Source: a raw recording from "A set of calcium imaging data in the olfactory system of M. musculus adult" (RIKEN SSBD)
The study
In vivo two-photon GCaMP imaging of sensory neuron cell bodies, their axon terminals in olfactory bulb glomeruli, and mitral/tufted cells, comparing activity during nasal airflow (natural breathing, artificial sniffing or continuous flow) and during odors at several dilutions.

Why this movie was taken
One of many odor recordings, not chosen for its content. A living, tracheotomized mouse; GCaMP3 in mitral/tufted cells (dendrites in glomeruli, inferred). Octylamine 1:100 (inferred from the label) is given for 12 s; onset at about 55 s is inferred from signal timing, not recorded. Artificial sniffing, one cycle per 0.6 s (inferred). Both panels show the same 509 x 24 µm strip, 0.66 µm per pixel, enlarged 3x. Top: fluorescence (gray, lightly smoothed). Bottom: dF/F against the 48-53 s mean, 4 µm blur: black no change, red +30%, yellow +80%, white +150% or more, blue -25%, cyan -50%. 264 frames, 0.106 s apart, each the mean of 3 scans, from 48.0 to 75.9 s of an 81 s recording. Motion and bleaching are uncorrected and detector offset is not subtracted, so drift can mimic signal changes.

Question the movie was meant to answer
Does fluorescence along the strip change around the odor period or with the sniff cycle, and if so where, when and in which direction?

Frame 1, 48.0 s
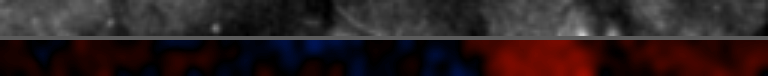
The strip crosses the glomerular layer of the olfactory bulb, where axons of sensory neurons sharing one odorant receptor converge on the apical dendritic tufts of a few dozen mitral and tufted cells. Those axons release glutamate onto the tufts, while periglomerular and short-axon cells inhibit both sides of the synapse. GCaMP3, inferred to be in the mitral/tufted dendrites, reports their calcium, a slow stand-in for synaptic drive and spiking. Each artificial sniff can itself excite sensory neurons, which in other work follow airflow even without odor, partly through mechanosensation (PMC7378796), so the experiment asks how octylamine adds to, or suppresses, this airflow-driven rhythm.

No odor is expected yet, but the bulb is not silent. One patch of neuropil about 70–80 µm wide, the size of a glomerulus, sits about 13% above its own 48–53 s mean. Tissue on one side is near its mean, and neuropil on the other, beyond a dark gap, is raised by about half as much. Such a sharply bounded rise suggests that tufts within one glomerulus are active together, probably through shared sensory input and dendritic coupling. Sniff-locked or spontaneous activity could explain it; a single frame cannot separate them. The faint, patchy deviations elsewhere are probably mostly noise. A thin curved process and a few bright spots, perhaps dendrites or small cell bodies, lie among the dimmer neuropil.

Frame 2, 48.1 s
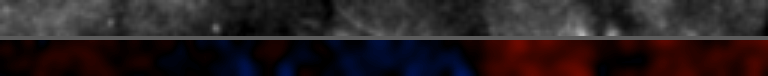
Calcium in the active glomerulus is already falling. Its tufts remain above baseline, but the elevation has dropped by very roughly a third within 0.1 s, and the middle of the patch has dimmed most. Its boundary stays sharp and in the same place, which supports the idea that the tufts share one input, and a simple tissue shift would be less likely to dim the whole patch this way. One step could still include noise.

If the fall is real, the excitatory drive has probably paused and the dendrites are pumping and buffering calcium away. GCaMP3 takes a few tenths of a second to release calcium, so the signal would lag the end of spiking. This would fit the falling phase of a sniff-driven transient, since the interval is only about a sixth of the 0.6 s cycle, but the next cycles must show whether it repeats.

The adjoining neuropil is slightly further below baseline, perhaps also between sniffs, though this is close to the noise and need not mean inhibition.

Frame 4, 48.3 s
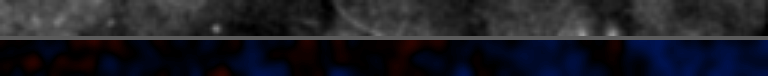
The calcium fall has run to completion: the active glomerulus was near its mean by 48.2 s and is now slightly below it. The neuropil across the dark gap, only weakly raised before, fell in parallel and ended at least as low. It probably belongs to a second glomerulus, so the earlier picture of one active glomerulus was too narrow. The gap between them, with its bright spots that may be cell bodies, changed much less and stayed in place, which argues against tissue movement.

Because the reference averages several seconds of sniffing, a dip below it is what the trough of a rhythm would look like and need not mean inhibition. Sensory drive has probably paused, leaving the tufts to clear calcium, though inhibition by periglomerular cells could speed the fall. The rest of the strip shows only patchy flicker, so its earlier dip gives little support for a shared sniff phase. Only a renewed rise would establish sniff locking.

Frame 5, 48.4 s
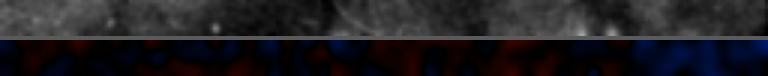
The first glomerulus has stopped losing calcium and is starting to gain it again. Its tufts climb from about 3% below their mean at 48.3 s to about 2% above it, while the neuropil across the dark gap has barely turned, still about 4% below. A 5% step is small, but the quiet neuropil elsewhere varies by only about 1% from frame to frame, so noise is an unlikely cause.

The timing suits sniff-driven input: the trough came about 0.3 s after the high level at 48.0 s, half of the inferred 0.6 s cycle. Sensory axons would then be releasing glutamate onto these tufts again, with calcium entry overtaking clearance.

Both glomeruli reached their low together, and the second is now slower to turn. One such frame does not establish a later input: a slightly weaker pulse, or a low point falling between frames, would look the same.

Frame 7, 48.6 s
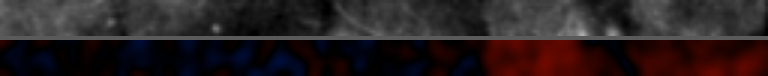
Both glomeruli have begun a new calcium transient, so the drive that paused around 48.3 s has returned. The first climbs to about 9% above its mean by 48.5 s and then nearly levels off at 10%. The second climbs in the same step from 4% below its mean to 3% above, and reaches about 7% at 48.6 s. Both are highest in this last frame of the interval, so the second differs mainly in being slightly smaller; neither a separate delayed input nor prolonged inhibition is needed to explain it.

The return comes about 0.6 s after the high level at 48.0 s, one inferred sniff cycle. Sensory axons are probably releasing glutamate onto the tufts with each airflow pulse, with calcium entering faster than the dendrites clear it. One repeat supports sniff locking but does not prove it.

The gap between the glomeruli stays within about 5% of baseline, and the rest of the strip only flickers, so airflow appears to recruit these glomeruli selectively.

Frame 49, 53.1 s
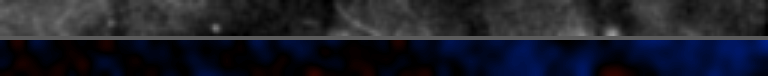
The two glomeruli are still being driven rhythmically, with no sign of odor yet. The present low is the trough of a cycle, not a new suppression: calcium in both was 7–9% below the mean at 52.6 s, rose to about 9% above it in the first and 5% in the second by 52.8–52.9 s, and fell back within about 0.2 s. Across the cycles since 48.6 s the period is 0.60 s, matching the inferred sniff cycle, which makes airflow-driven glutamate release the likeliest cause, with the tufts clearing calcium between pulses.

The two pulse almost as one: averaged over these cycles, the second trails by only about 0.01–0.03 s, less than one frame, and its swing is nearly as large as the first's. Their sensory axons therefore probably receive the airflow pulse together with similar strength. A shared interneuron rhythm could contribute, though inhibition alone would not produce the rises. The gap stays near baseline and structures elsewhere hold position, so movement cannot explain the pulses. The remaining neuropil shows no comparable rhythm.

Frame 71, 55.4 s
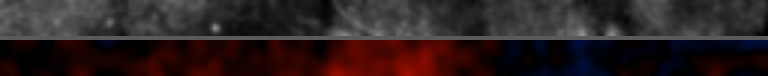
A third glomerulus has now been recruited, probably by octylamine. The neuropil containing the thin curved process showed no clear airflow rhythm and sat within about 2% of its mean through 55.3 s, then rose to about 12% above it within one 0.1 s step. Its sensory axons have probably begun releasing glutamate, pushing the tufts to fire and admit calcium together. The dimmer neuropil beyond it, away from the two airflow-driven glomeruli, rises by only 4–5%, through milder input or scattered and out-of-focus light.

The airflow-driven pair completed an ordinary cycle: both were low at 54.9–55.0 s, rose to about 10% and 6% at 55.2 s, and were back near their means by 55.4 s. The new rise thus starts as theirs ends, suggesting different inputs with different timing within the sniff. Their fall is no deeper than earlier troughs, so it does not show odor suppression.

Stable spots argue against sideways movement. Because odor onset was inferred from signals like this one, the attribution needs later cycles.

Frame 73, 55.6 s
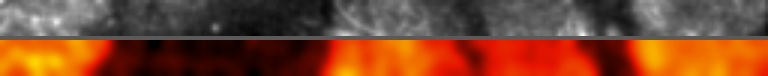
Octylamine has probably recruited a fourth glomerulus and strongly driven the airflow-responsive pair, within about 0.2 s. Order differs by glomerulus: the third, already rising at 55.4 s, reaches about 40% above its mean by 55.5 s and 48% by 55.6 s, slowing as it goes. The second and the previously quiet neuropil at the far end climb above 20% at 55.5 s and reach about 55% by 55.6 s. The first is only at 4% at 55.5 s, then jumps to about 32%.

These rises are several times the airflow transients of about 10%, which favors odor input. The first and second pulsed together during airflow, yet the first now trails by nearly 0.1 s, so a fixed indicator lag cannot explain the order. Receptor affinity probably sets when each axon population fires; in other work, glutamate input to different glomeruli also begins at different times after an inhalation (PMC8059884). Early periglomerular inhibition could also delay the first.

The dim neuropil between the third and fourth glomeruli stays near 5%, although both neighbours have grown several-fold. Light scattered from them should have grown too, so this is more likely a weak, diffuse response. Sharp, stationary borders argue against movement.

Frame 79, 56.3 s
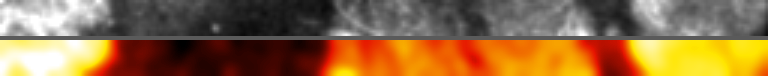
Octylamine now drives the four glomeruli with distinct rhythms. In the third, tuft calcium falls from about 48% above its mean to roughly 20% by 56.0 s, then rebounds to about 52% by 56.3 s. Its peaks are about 0.63 s apart, which at this frame rate fits the 0.6 s airflow cycle and supports odor-driven input that pauses between sniffs.

The first keeps loading calcium while the third clears it. It peaks near 69% at 55.8 s, sinks to about 45% by 56.1–56.2 s, and only then turns up, so its lag of about 0.2 s behind the third persists into a second cycle. The second peaks with the first, near 79%, but dips only to about 67% and turns up sooner.

The fourth never declines: its rise slows near 95–100% at 55.8–56.0 s, then it climbs to about 133%. Its tufts probably receive stronger or longer input, so transients summate. Slow GCaMP3 decay contributes, but the third's deep trough makes it an unlikely sole cause. The gap beside the second rises more slowly, to about 20%, so its cells or dendrites are also drawn in, though light from the bright neighbours may add to this. The dim neuropil remains only slightly raised, arguing against a strip-wide artifact.

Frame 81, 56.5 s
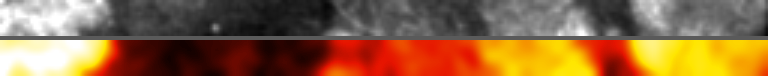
Octylamine's second clear cycle again separates neighbouring glomeruli in phase. The third glomerulus loses calcium at once, from about 52% above its mean at 56.3 s to roughly 32% by 56.5 s, while the adjoining first climbs from about 59% to 71% by 56.4 s and then levels off. The first peaks 0.1–0.2 s later, about a quarter of a sniff cycle. Because two abutting glomeruli move in opposite directions here, focus shift or scattered light cannot explain it.

Sensory axons to the third probably fire early and briefly in each sniff, leaving its tufts to clear calcium while later axons still drive the first. Periglomerular or short-axon cell inhibition could sharpen the third's fall, but calcium alone cannot show this.

The second holds near 87%, then sags to 80% as the first levels, so it again runs slightly ahead. The fourth stays near 135% without a dip, consistent with sustained or summating input, although its brightest part exceeds the top of the dF/F scale, so its true level is somewhat higher. The gap creeps up to about 25% while its neighbours turn, which suggests slowly accumulating calcium of its own. The dim neuropil remains barely raised.

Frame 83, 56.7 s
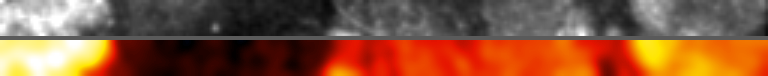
The third glomerulus has started its next odor-driven cycle while the neighbouring first is still emptying. Calcium in the third bottoms out near 26% above its mean at 56.6 s, then rises to about 34% by 56.7 s, as the first falls from about 70% to 43%. The two have swapped directions since the last interval, as expected if their sensory axons release glutamate at different points in the same sniff. The third's troughs, at 56.0 and 56.6 s, are about 0.6 s apart, one inferred sniff.

The second also loses calcium, from about 80% to 62%. Its margin beside the gap starts higher and falls as far, from nearly 100% to about 75%, so the whole glomerulus follows the sniff. Those marginal dendrites may be more strongly driven, or have a lower resting signal.

The fourth now dips too, from about 137% to 128%, together with the first and second. This is its first clear loss during the odor. Its tufts therefore also feel the pause between sniffs, but most of their calcium load outlasts it. The gap holds near 23–25% while the glomeruli on both sides fall, so its signal is not simply their scattered light. The dim neuropil stays close to baseline.

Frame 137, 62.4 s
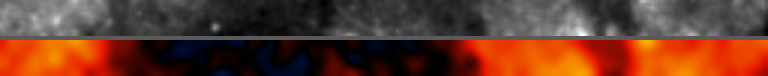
Several seconds into the odor, the four glomeruli have parted ways, probably through adaptation of different strength. The third has lost nearly all of its response: its tufts now pulse only between about 0 and 5% above the pre-odor mean, still peaking before the first, with a small patch at one margin staying near 13%. The fourth has fallen from about 135% above its mean to 40–50%.

The first and second still pulse, from about 23% in the trough at 62.1 s to 45% by 62.3 s. They now turn together, and their swing of more than 20% exceeds the pre-odor swing of about 15%, so odor input probably continues. The fourth pulses with them by nearly 10%, on a level that has fallen about threefold. The gap keeps a slow elevation near 20%.

Bleaching could not silence the third while sparing its neighbour. Its sensory neurons may have desensitized in the nose: in other work, after 30 s of odor glomeruli responded less to odor but normally to stimulation of their axons, which points to the periphery (PMC4585128). Presynaptic inhibition or synaptic depression could still contribute; dendritic calcium cannot separate these. The dim neuropil is back at its mean.

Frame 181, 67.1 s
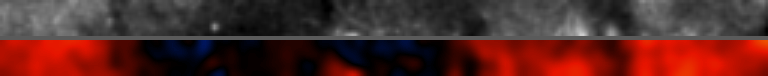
The odor response has kept shrinking, and it was already weak before octylamine's inferred end near 67 s. Adaptation therefore explains the decline better than odor removal. The first and second glomeruli now cycle between about 11–14% above their pre-odor mean at 66.9 s and 30% at 66.6 s, compared with peaks of 45% at 62.3 s. That swing approaches the airflow rhythm, but its floor stays raised, probably through residual odor input or uncleared calcium. Both have begun the next rise at 67.1 s, with the second a few percent higher but no longer clearly separated in time.

The fourth has fallen to roughly 20–27% with only shallow modulation, so its strong early drive was not sustained. Desensitized sensory neurons or reduced glutamate release could explain both declines.

Most of the third now sits 1–4% below its mean through most of the cycle. The dim neuropil beside it stays at its mean and the strip has shifted by less than 0.5 µm, so neither bleaching nor sideways drift explains the dip well. Mild suppression, by interneurons or by loss of tonic sensory input, is more likely, although it is small. The structure at its margin stays bright, so some dendrites there may remain active.

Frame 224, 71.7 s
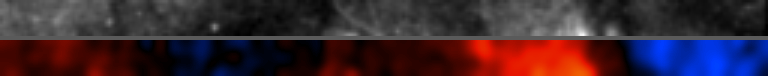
As octylamine ends near 67.4 s, about 12 s after the first response, the paired airflow-driven glomeruli diverge. After a last pulse to 34% at 67.2 s, the second falls through its mean at 67.7 s to about 18% below it by 68.9 s, then stays flat through sniff after sniff. Its tufts have lost both the rhythm and the tonic activity built into the reference. The collapse follows odor end in three repeat recordings too, and structures beside it hold position, so focus drift is a poor explanation. Its airflow-sensitive axons may have fallen silent, or interneurons may be inhibiting its tufts or axon terminals. In other work, suppressed mitral/tufted calcium during odor nearly always came with reduced glutamate input (PMC8059884), which favors a loss at the input.

The first also dips, to about 4% at 68.2 s, but then climbs. By 71.2–71.6 s it cycles between 24% and 32%, about half its pre-odor swing on a raised floor. Because it fell first, this suggests rebound excitation rather than residual odor. The fourth relaxes to about 9%.

The third swings from about 5% below its mean at 67.5 s to 7% above by 68.4 s, again in all repeats. This looks like release from mild suppression, and bleaching cannot produce it.

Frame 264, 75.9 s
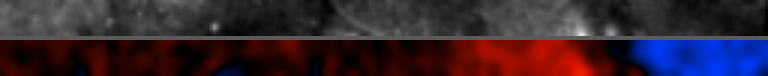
The first glomerulus is settling back toward its airflow rhythm, while its neighbour stays shut down. Tuft calcium in the first falls from about 21% above its pre-odor mean at 75.3 s to roughly 9% at 75.6 s, then recovers to about 20% by 75.9 s: one 0.6 s sniff cycle. Its level has dropped from near 30% at 71.7 s, so the slow rebound is probably fading. Its pulses now come about 0.2 s later in the cycle than before the odor, so the circuit has not simply returned to its starting state; weaker or delayed input, or early inhibition, could shift them.

The second remains about 19% below its mean with almost no pulse, more than 8 s after octylamine's inferred end. Because the first still pulses, airflow is evidently reaching the nose; the loss is more likely specific to this glomerulus, through silenced sensory axons or lasting local inhibition.

The third and fourth sit about 5% above their means, so their odor responses are essentially over. The third, however, now shows a faint pulse of about 4% per sniff that it lacked before the odor, so airflow may be reaching its tufts more effectively. The dim neuropil's faint late rise is near noise.

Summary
Sensory axons expressing one odorant receptor converge on a glomerulus and release glutamate onto mitral/tufted tufts, whose drive is reported here by calcium. Before odor, two glomeruli (first and second) pulsed together every 0.60 s, by about 7% either side of their means, probably because airflow itself excites their axons. From 55.4–55.6 s, presumably with octylamine, all four glomeruli responded: third, then second and fourth, then first. By 56.5 s the fourth reached at least 137%, while the first cycled about a quarter-sniff behind the third. The gap beside the second rose slowly, to about 25%. Responses then declined unequally. By 62.4 s the third was near its mean, the fourth at 40–50%, and the first and second still pulsed to 45%. From about 67.4 s, 12 s after onset, the second collapsed to 18–20% below its mean and lost its rhythm, the first dipped and then rebounded to about 30%, and the third moved from slightly below to slightly above its mean. At 75.9 s the second was still low and the first still pulsing.

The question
Yes, with strong regional differences. Around the inferred odor period four glomeruli brightened, by about 50% (third) to about 137% (fourth) at their peaks, while the dim neuropil between the third and fourth rose only about 5%, which argues against a strip-wide artifact. Afterward the second fell below its mean (67.7–75.9 s). The same order of onset, fall in the second and rebound in the third appear in three repeat recordings, and the strip shifts by less than 0.5 µm, so drift is an unlikely cause. Fluorescence also follows a 0.60 s cycle: in the first and second before odor, in all four during it, and afterward in the first and faintly in the third. Airflow was not recorded, so sniff locking is inferred, but the match to the stated cycle is close. Odor onset was inferred from similar signals; responses begin and end about 12 s apart in every repeat, which fits the odor pulse, but there is no blank trial.

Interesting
1. Glomeruli that pulse together to airflow separate during odor: the first peaks 0.1–0.2 s after the third and starts last in all four recordings. Receptor affinity or early inhibition could set this order. Confidence in the order is high, in the cause low. Imaging axon terminals with recorded airflow, across concentrations, would test it.

2. Adaptation differs: the third's response is nearly gone by 62.4 s, while the first and second persist. Sensory neurons may desensitize in the nose, as in other work (PMC4585128), or release less glutamate. The difference is certain, its cause unknown. Imaging axon calcium and glutamate release, with GABA-B receptors blocked, could separate these.

3. Odor end leaves opposite aftereffects: the second goes silent for at least 8 s while the first rebounds, its pulses shifting about 0.2 s later in the sniff. Silenced airflow-sensitive axons or lasting local inhibition could explain the second. Confidence in the event is high, since it repeats; imaging axon calcium and glutamate in both glomeruli, then blocking GABA locally, would test the mechanism.

